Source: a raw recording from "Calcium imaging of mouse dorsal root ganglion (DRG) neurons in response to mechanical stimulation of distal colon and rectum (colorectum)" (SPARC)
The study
The authors image whole DRGs (T12 to S1) ex vivo, still connected to the colorectum, in 32–34°C Krebs solution. The colorectum is distended, sheared by fluid flow, then perfused with chemicals, to characterise the afferents' chemosensitivity and map their locations.

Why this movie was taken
It is one of many recordings across ganglia and stimuli. This is the T12 ganglion of mouse 20200602 (male, 26.4 weeks, zymosan group); the file name indicates mucosal shear (protocol 20–30 ml/min). VGLUT2 sensory neurons express GCaMP6f, brighter when calcium rises; only a small share of a ganglion's neurons serve the colon. Top: widefield fluorescence, reduced in size. Bottom: same field, aligned, each spot's rise over baseline relative to its surroundings (black none, white 5%), lightly smoothed in space and time. It hides field-wide changes; focus shifts, movement or debris can also light it up, and rings or crescents during shifts are probably dust. 175 frames, 0 to 33.9 s, one kept in 16 of 2800, so brief events can be missed. Stimulus onset and scale are not recorded.

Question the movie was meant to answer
Do any neurons in this ganglion change calcium during colorectal mucosal shear, and if so which, where and when?

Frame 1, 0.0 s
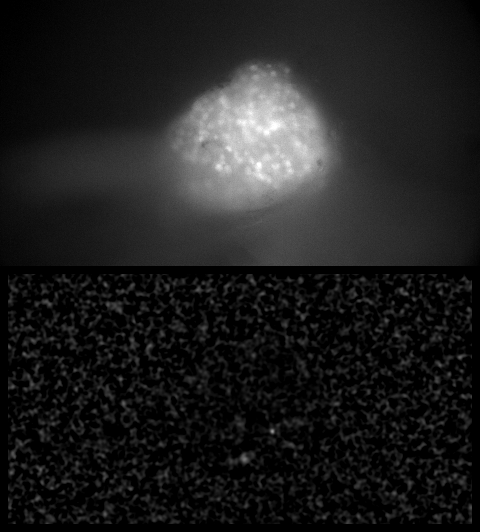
The T12 dorsal root ganglion holds the cell bodies of sensory neurons, a small share of which send one axon branch through the splanchnic nerves to the colon and the other into the spinal cord. When flow shears the mucosa, force-gated channels in the endings can depolarise them. Spikes then travel to the ganglion and, as known from other work, invade the soma and open voltage-gated calcium channels; GCaMP6f reports that calcium, rising quickly and decaying over hundreds of milliseconds or longer. The experiment asks which somata, if any, join in. Zymosan, used elsewhere to sensitise colorectal afferents, might lower their threshold.

Here the ganglion is largely quiet. Many round somata glow in the raw image, but steady brightness reflects indicator level, resting calcium and focus, not firing. The lower margin is blurred because the tissue curves out of focus, and a dim band, probably a nerve or root, leaves one side.

Against baseline, only two small spots stand out: a compact one among the lower, brightly labelled somata, and a broader one in the blurred margin below them. The first could be a neuron already slightly active, perhaps spontaneously; the second could equally be movement or focus. One frame cannot tie either to shear.

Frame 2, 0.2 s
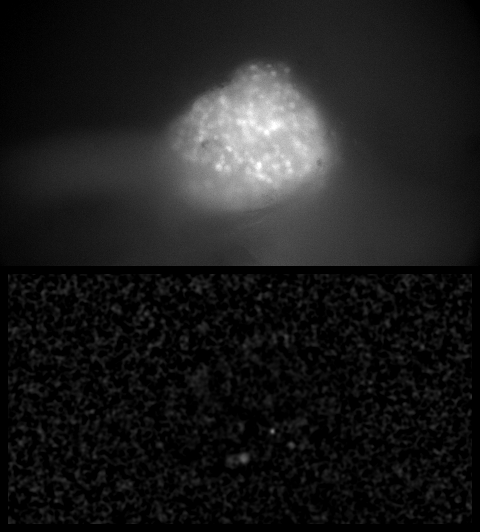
The ganglion stays almost entirely quiet, and no neuron clearly starts a new response over this fifth of a second. The compact spot among the lower somata holds its place and roughly its strength, which makes random noise less likely. A calcium rise could last this long, because GCaMP6f decays slowly enough to carry one burst of spikes across both frames, and continued low-rate firing would look the same. A small focus offset from baseline would also persist.

The broader spot in the blurred margin also persists, now with a fainter patch beside it. Its width would fit light from a deeper, out-of-focus soma, perhaps with a neighbour, but tissue movement remains possible. A very faint third spot lies between the lower somata and the margin, too weak to call a response. The fainter background grain is probably from the temporal smoothing, not a fall in calcium. Nothing yet marks the arrival of a shear-evoked volley.

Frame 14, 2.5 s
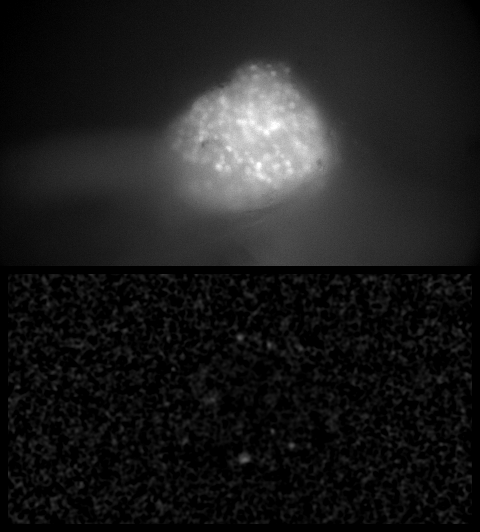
The ganglion still shows no clear shear-evoked response; instead, the early candidates diverge. The compact spot among the lower somata loses roughly 40% of its signal over about two seconds, from about 4% to 2.6% above its surroundings, and remains small but visible. If it is a neuron, its firing probably stopped or slowed before or around the start of the recording, while pumps and mitochondria cleared calcium from the soma; one brief burst reported by GCaMP6f would usually fade sooner. A slow focus drift could produce the same smooth decline.

The broad spot in the blurred margin holds while its fainter partner disappears, so the two do not share one time course. Sustained calcium in a deeper soma is possible, but so is a lasting optical offset. The third spot, which I called very faint, has stayed in place throughout, so it is unlikely to be random noise.

From about 1.8 s, weak spots appear along the ganglion's upper tip, with a diffuse patch following on the nerve side. Their low strength and position near the tissue edge suggest slight local movement at least as much as recruited neurons.

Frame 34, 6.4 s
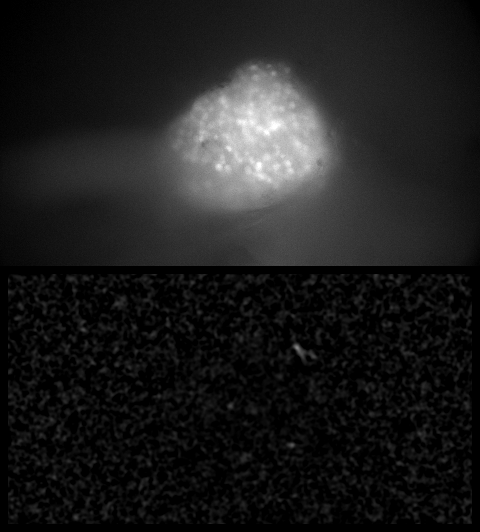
The ganglion still gives no convincing shear-evoked response, and most of the early candidates return toward baseline. The compact spot among the lower somata keeps fading smoothly, to about 1% above its surroundings, as calcium clearing from one soma or a slow focus drift would. The broad spot in the blurred margin persists until about 4.7 s, then weakens to a trace by 6.4 s. A deeper neuron that stopped firing and cleared its calcium could do this, but so could tissue settling back into focus. The tip spots fade by about 3.9 s, then flicker back between about 4.9 and 5.6 s, and the nerve-side patch returns briefly around 4.5 s; none builds into a sustained rise, so small local movements near the edge remain the likelier cause.

The third spot fades after 3.1 s and is back by 6.4 s. Renewed firing in one soma is possible, though so weak a signal could also wax and wane with small focus changes.

At 6.4 s a forked streak appears abruptly on the ganglion's upper flank, away from the nerve. DRG somata are rounded, so edge movement or drifting debris is more likely than calcium. A faint compact spot inside the ganglion, first detectable at about 6.2 s, needs confirmation.

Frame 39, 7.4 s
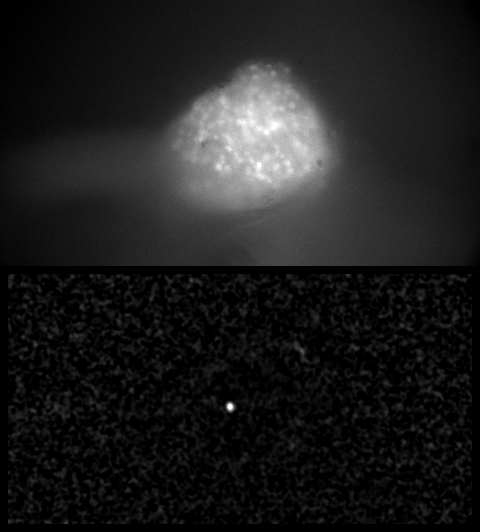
One neuron in the ganglion's interior, toward the nerve side and just above the brightest lower somata, now shows the first convincing calcium response. The faint compact spot from 6.4 s strengthens in every frame, staying round and fixed, and is near or above the 5% display limit by 7.2–7.4 s, so its true peak may be hidden. A single spike would make GCaMP6f rise within about a tenth of a second, so this climb over roughly a second, only partly stretched by smoothing, probably reflects repeated spikes whose calcium entry outpaces clearance.

Its neighbours stay at baseline, which argues against focus drift and would suit a sparse colonic afferent. With shear onset unrecorded, spontaneous firing remains possible.

The flank streak strengthens until about 6.8 s, is nearly gone by 7.2 s and faintly returns, while the neuron keeps rising. That mismatch makes shared movement an unlikely cause of the neuron's signal. The weak third spot also fades, so it still lacks support as a responder.

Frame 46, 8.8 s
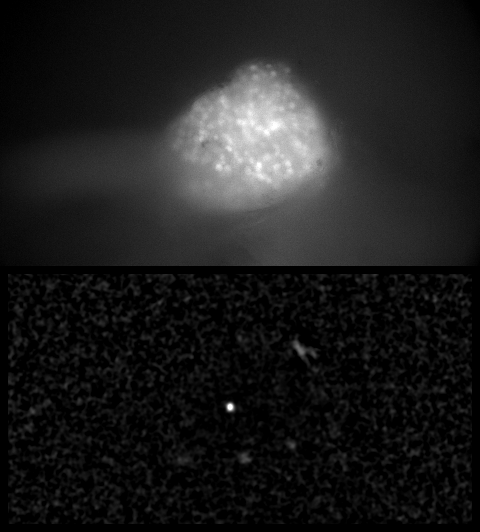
The responding interior neuron keeps its calcium high throughout this interval. Its fluorescence climbs to about 11% above its surroundings near 8 s, roughly twice the display limit, and shows no clear decline by 8.8 s. GCaMP6f usually falls substantially within a second after one short burst, so continued firing is the likelier explanation, with calcium entry roughly matching removal by pumps and mitochondria. A slowly adapting afferent under maintained shear would behave this way, as would ongoing spontaneous discharge. In other mouse work, mucosal afferents are usually silent at rest and answer light stroking with only a brief burst (PMC6288476), so this signal is not yet typical of that class.

No second neuron convincingly joins. A diffuse patch in the ganglion's side away from the nerve comes and goes, and from about 8.2 s weak, broad patches gather along the lower edge and blurred margin. The flank streak vanishes by 7.8 s and returns by 8.6 s. The ganglion as a whole does not measurably shift, so local edge movement or a slight focus change is more likely than bulk motion. The neuron's steady signal through these swings further supports genuine calcium elevation.

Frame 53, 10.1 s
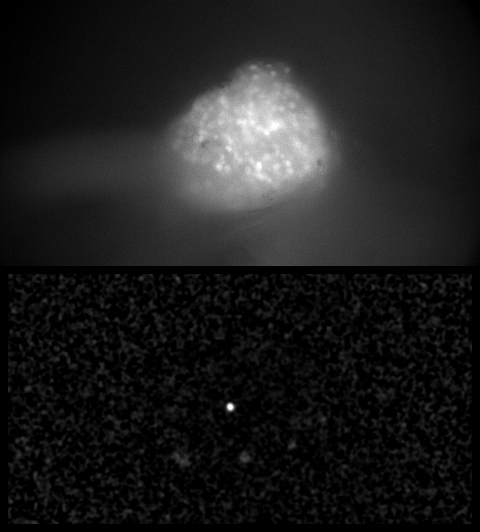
The responding interior neuron still holds its somatic calcium high, now nearly three seconds after reaching the display limit, but it has already slipped a little from its peak. Its fluorescence falls from about 11% to about 9.5% above its surroundings, while the soma stays round and fixed. One short burst would be unlikely to sustain GCaMP6f this long, so repeated firing remains the best explanation, with the small drop perhaps marking early adaptation of the discharge. That would suit an afferent adapting under maintained shear, but without a known shear onset it cannot be separated from ongoing spontaneous discharge.

No other soma joins convincingly. Three weak patches along the lower edge and blurred margin persist, while the flank streak vanishes by 9.2 s, briefly returns with another streak along the ganglion's edge at 9.7 s, and is gone by 10.1 s. The two therefore do not share one cause: the streaks look like edge movement or debris, whereas the patches could be a slow focus offset or weak activity in deeper, blurred neurons.

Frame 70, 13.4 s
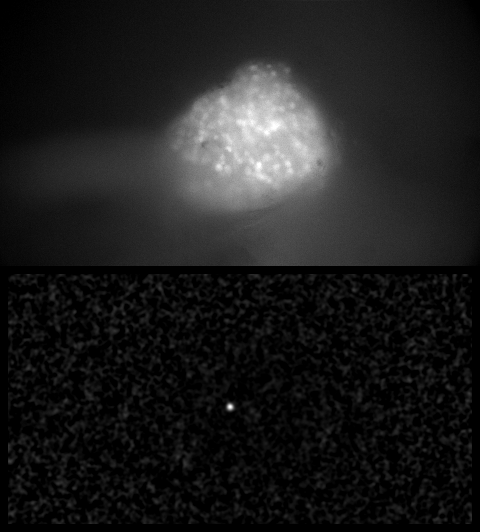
The responding interior neuron is still loaded with calcium but is slowly losing it. Its signal stays fixed and round, and its fluorescence holds near 9% above its surroundings until about 12.3 s, then steps down to about 7% by 13.4 s. About six seconds after crossing the display limit, more than half of the peak therefore remains. GCaMP6f unbinds calcium much faster than that, so the neuron is probably still firing at a falling rate, as an adapting afferent would under maintained shear. Slow release of calcium from mitochondria, known to prolong somatic transients in DRG neurons after heavy firing, could give the same tail with few new spikes, though a step is easier to explain by a change in firing rate.

No other soma joins. Most of the weak patches along the lower edge and in the blurred margin fade by about 12.5 s, and the one nearest the nerve is barely above the grain by 13.4 s, so none gains support as a responder. The flank streak shows most clearly at 12.1–12.3 s, without any matching jump in the neuron.

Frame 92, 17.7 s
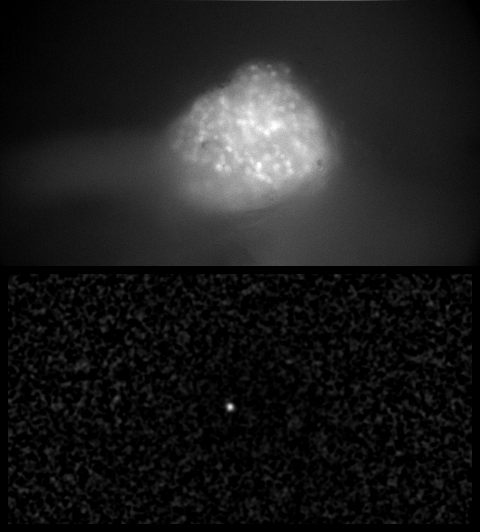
The responding interior neuron keeps its somatic calcium elevated, now about ten seconds after it first crossed the display limit, and recovers only slowly and unevenly. The decline seen at 13.4 s does not continue steadily: the signal recovers to 7–8% above its surroundings through 15.2 s, dips to about 5% at 16.4–16.6 s, and returns to about 6% by 17–17.7 s. This uneven plateau favours continued firing at a lower, fluctuating rate, with each new spike topping up calcium as pumps remove it. Mitochondrial release after the spikes stop could also hold a plateau, though it would less readily explain small rebounds.

The rest of the ganglion stays at or near baseline. The patch in the blurred margin is almost gone. The flank streak returns clearly at 14.4 s and faintly around 17 s; its forked shape, always in one place on the edge, points to a structure there moving slightly rather than to a soma, and the neuron does not change with it. One active soma among many silent neighbours remains compatible with a sparse colonic afferent, but does not establish that shear drives it.

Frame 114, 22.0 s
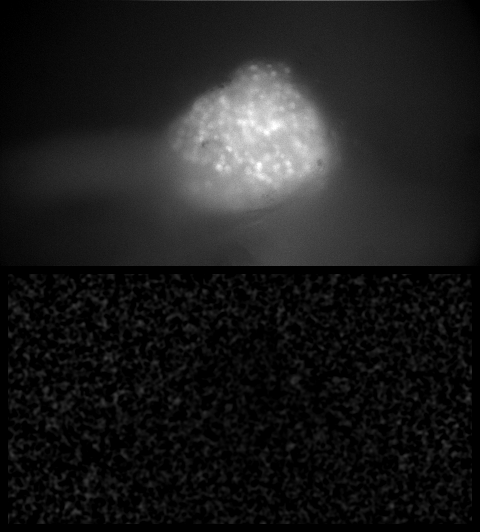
The responding interior neuron now ends its sustained response and clears its calcium. Its fluorescence, still about 6% above its surroundings at 17.7 s, falls with a time constant of about two seconds, is down to 1–2% by 20 s, and leaves only a trace at 22.0 s. After a plateau of about ten seconds, this suggests that firing stopped or dropped sharply around 17.7–18.5 s, after which pumps and mitochondria removed calcium without new entry to oppose them. It weakens the idea that mitochondrial release held the plateau, although exhaustion of such a store could also end it. The flow may have stopped, the ending may have adapted, or a spontaneous episode may have ended; without stimulus timing these cannot be separated.

As it recovers, a second soma, closer to the nerve-side edge, gives a small transient of its own: from about 20.7 s it rises roughly 3% above its surroundings, then fades by about 21.6 s. It is compact and the ganglion does not shift, so a short burst of spikes is likely. The weak spot at the lower edge, away from the nerve, also returns at about 21–22 s; a neuron is possible there, but so is a focus change. A faint flank streak at 20.7 s is gone by 21.2 s, before the second soma's signal fades.

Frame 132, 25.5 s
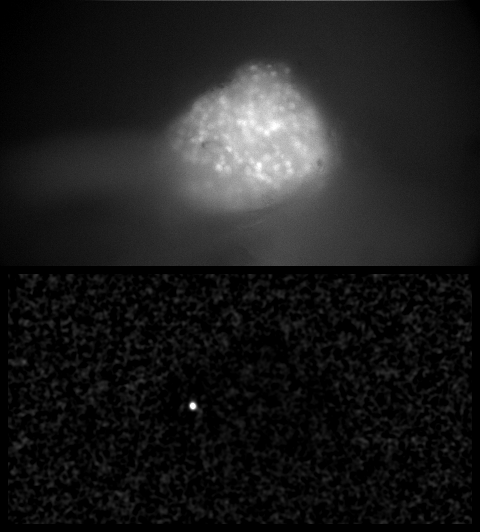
A second neuron now mounts a full calcium response, closer to the nerve-side edge of the ganglion than the first responder. It is the same soma that gave a small, brief transient just before 22 s. It is back at baseline by 23.2 s, detectable again at about 23.4 s, and then climbs over about two seconds to about 14% above its surroundings at 25.5 s, well beyond the display limit. As with the first neuron, such a climb suggests calcium building up over repeated spikes, and the earlier small transient suggests that it fired a short burst first. The signal stays round and fixed while neighbouring somata remain quiet, which makes a focus shift or passing debris unlikely.

The first responder stays at or within about 2% of baseline, so the two cells do not share one time course. If shear drives both, their endings may lie in different places or differ in threshold and adaptation; the second might even respond to the end of flow. Independent spontaneous firing fits equally well without stimulus timing. Flank streaks flicker at 22.6, 24.0 and 25.1 s, while the neuron rises smoothly through them, so they do not explain it.

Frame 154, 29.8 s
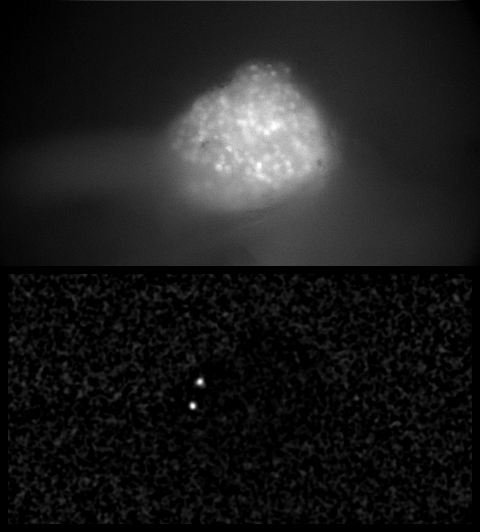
A third cell joins now, on the nerve-side flank a little nearer the ganglion's tip than the second responder. A weak flicker at 28.4–28.6 s comes first; then from about 29.2 s its calcium climbs in successive frames to about 8% above its surroundings by 29.8 s. This upstroke takes about a second, much like the first neuron's, so a train of spikes, each adding calcium before the last is cleared, explains it as well as one abrupt burst. The signal is compact and the ganglion does not shift, so debris or movement is unlikely, although a faint shoulder on one side may be a neighbouring soma or out-of-focus light.

The second neuron holds a flat peak near 14% until about 27.5 s and then declines steadily to about 9% by 29.8 s, although the clipped signal still looks strong. A high level lasting two seconds favours repeated firing over one short burst, and the slow fall suggests adapting discharge or slow clearance. The first stays silent. Such staggered onsets suit endings with different thresholds or positions, or independent spontaneous firing. Faint streaks on the opposite flank at 26.5 and 27.7–28.4 s have no counterpart in the second neuron's smooth course.

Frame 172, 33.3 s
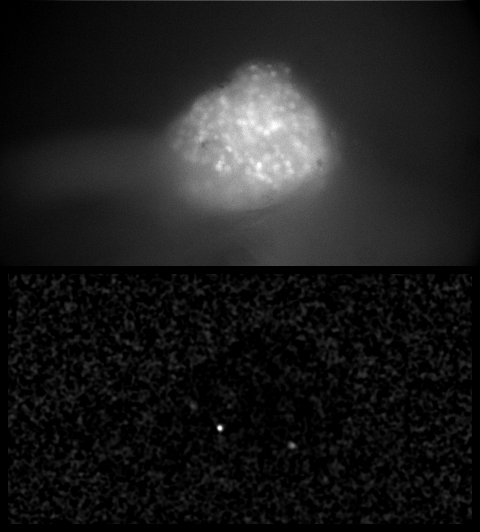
The active set turns over: two neurons recover while another begins to respond. The third cell peaks at about 9.5% above its surroundings at 30.2–30.4 s, then loses calcium with a time constant of about half a second and is nearly back at baseline by 31.6 s. Such a brief event fits roughly a second of firing that stopped abruptly, and shows that GCaMP6f can follow a fast recovery here. The second neuron instead continues its nearly straight decline, from about 9% to about 2% by 33.3 s. Its fall is too slow for the indicator, so its firing probably slowed gradually or its calcium load took longer to clear.

Among the lower somata on the nerve side, a compact signal emerges at about 31.6–32.0 s and climbs to about 9% by 33.3 s, again suggesting repeated spikes. It lies several soma widths from the first responder, so it is a fourth cell.

The spot near the lower edge, away from the nerve, where weak signals have come and gone since the start, rises from about 30 s to a plateau of 3.5–4%. It is compact and fixed, and the blurred margin does not change with it, so a dim or deeper neuron is likely, though a local focus offset is not excluded.

This staggered activity resembles independent discharge more than one synchronous shear-evoked volley, but staggered thresholds remain possible.

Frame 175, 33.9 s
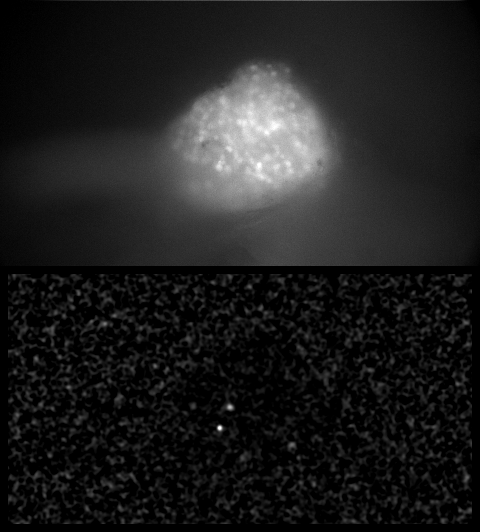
The first responder begins to load calcium again just as the recording ends. Its soma is only a trace at 33.3 s and brightens to about 5% above its surroundings by 33.9 s, at the same place as its long episode earlier. Spikes are again probably arriving faster than calcium is cleared, about 27 s after the first onset. Its peak is not captured, and the noisier last frame, probably from temporal smoothing running out of frames, makes its final strength less certain.

The fourth neuron, among the lower somata, stays near its peak of about 10%, consistent with continued firing. The second responder remains at about 2%. The lower-edge spot stays about 3% above its surroundings, slightly below its plateau, and so remains a possible fifth cell.

Overall, four scattered neurons show calcium episodes with staggered onsets from about 6 s, while most stay quiet. Without shear timing, the movie cannot separate evoked firing from spontaneous firing.

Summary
DRG neurons carry signals from the colon to the spinal cord. Spikes that invade the soma open calcium channels, and GCaMP6f reports the resulting calcium, so a lasting signal implies repeated spikes or slow clearance. Most somata in this T12 ganglion stayed at baseline throughout. One nerve-side interior neuron began loading calcium at about 6.2 s, peaked near 8 s at about 11% above its surroundings, slipped unevenly to about 6% by 17.7 s, then recovered by 20–22 s. A second neuron, nearer the nerve-side edge, gave a small transient at 20.7–21.6 s, rose again from 23.4 s to about 14%, and declined steadily from about 27.5 s to 2% at 33.3 s. A third rose from about 29.2 s, peaked at 30.2–30.4 s and was nearly gone by 31.6 s. A fourth, among the lower somata, rose from about 31.6 s and remained active at the end. By 33.9 s the first neuron was rising again at the same place.

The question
The movie answers this partly. Four neurons change calcium, all on the nerve side of the ganglion's centre. The clearest evidence is at 7.4–17.7 s for the first neuron, 24.5–31 s for the second, 29.6–30.8 s for the third and 32.3–33.9 s for the fourth. Their signals are round, fixed and independent of each other, and the ganglion as a whole does not measurably shift, which argues against movement. A fifth candidate at the lower edge, away from the nerve, waxes and wanes at one fixed place and reaches about 4% after 31 s; a compact spot fading from the first frame could be the tail of an earlier response. The forked flank streak recurs at one place on the edge, here and in a distension recording of the same ganglion, so it is probably a moving edge structure. Whether shear caused any episode cannot be decided, because flow onset is unknown and the onsets are staggered. Nor does the movie show that these neurons innervate the colon. Caution is warranted: mucosal afferents are only about 4% of mechanosensitive splanchnic afferents in other mouse work, and typically answer with a brief burst (PMC6288476).

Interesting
First, one neuron responds twice, about 27 s apart. In the recording of this ganglion labelled as distension, at matching focus, the same soma is already about 10% up in the first frame and recovers over about ten seconds. Recurrent activity under two labels suits spontaneous firing, perhaps promoted by zymosan, or a cell sensitive to more than one mechanical stimulus; mucosal-class afferents should ignore distension. I am confident of the repeat, not of its cause. Long no-flow recordings, with gut pressure logged and vehicle-treated controls, would test it.

Second, the neurons clear calcium at very different speeds: the third falls with a time constant of about half a second, the first about two, and the second declines almost linearly over six. The fast one shows that the indicator is not the limit, so the slow ones probably kept firing at a falling rate or cleared a larger load. Confidence is moderate. Timed shear with single-axon spikes recorded alongside would separate these explanations, as would blocking mitochondrial calcium uptake.

Third, the second, third and fourth neurons are silent in that distension recording, so they are the better candidates for shear-selective cells. One short recording of each kind, with unknown onsets, makes confidence low. Repeated, timed, interleaved shear and distension, with retrograde tracing from the colon, would test it.

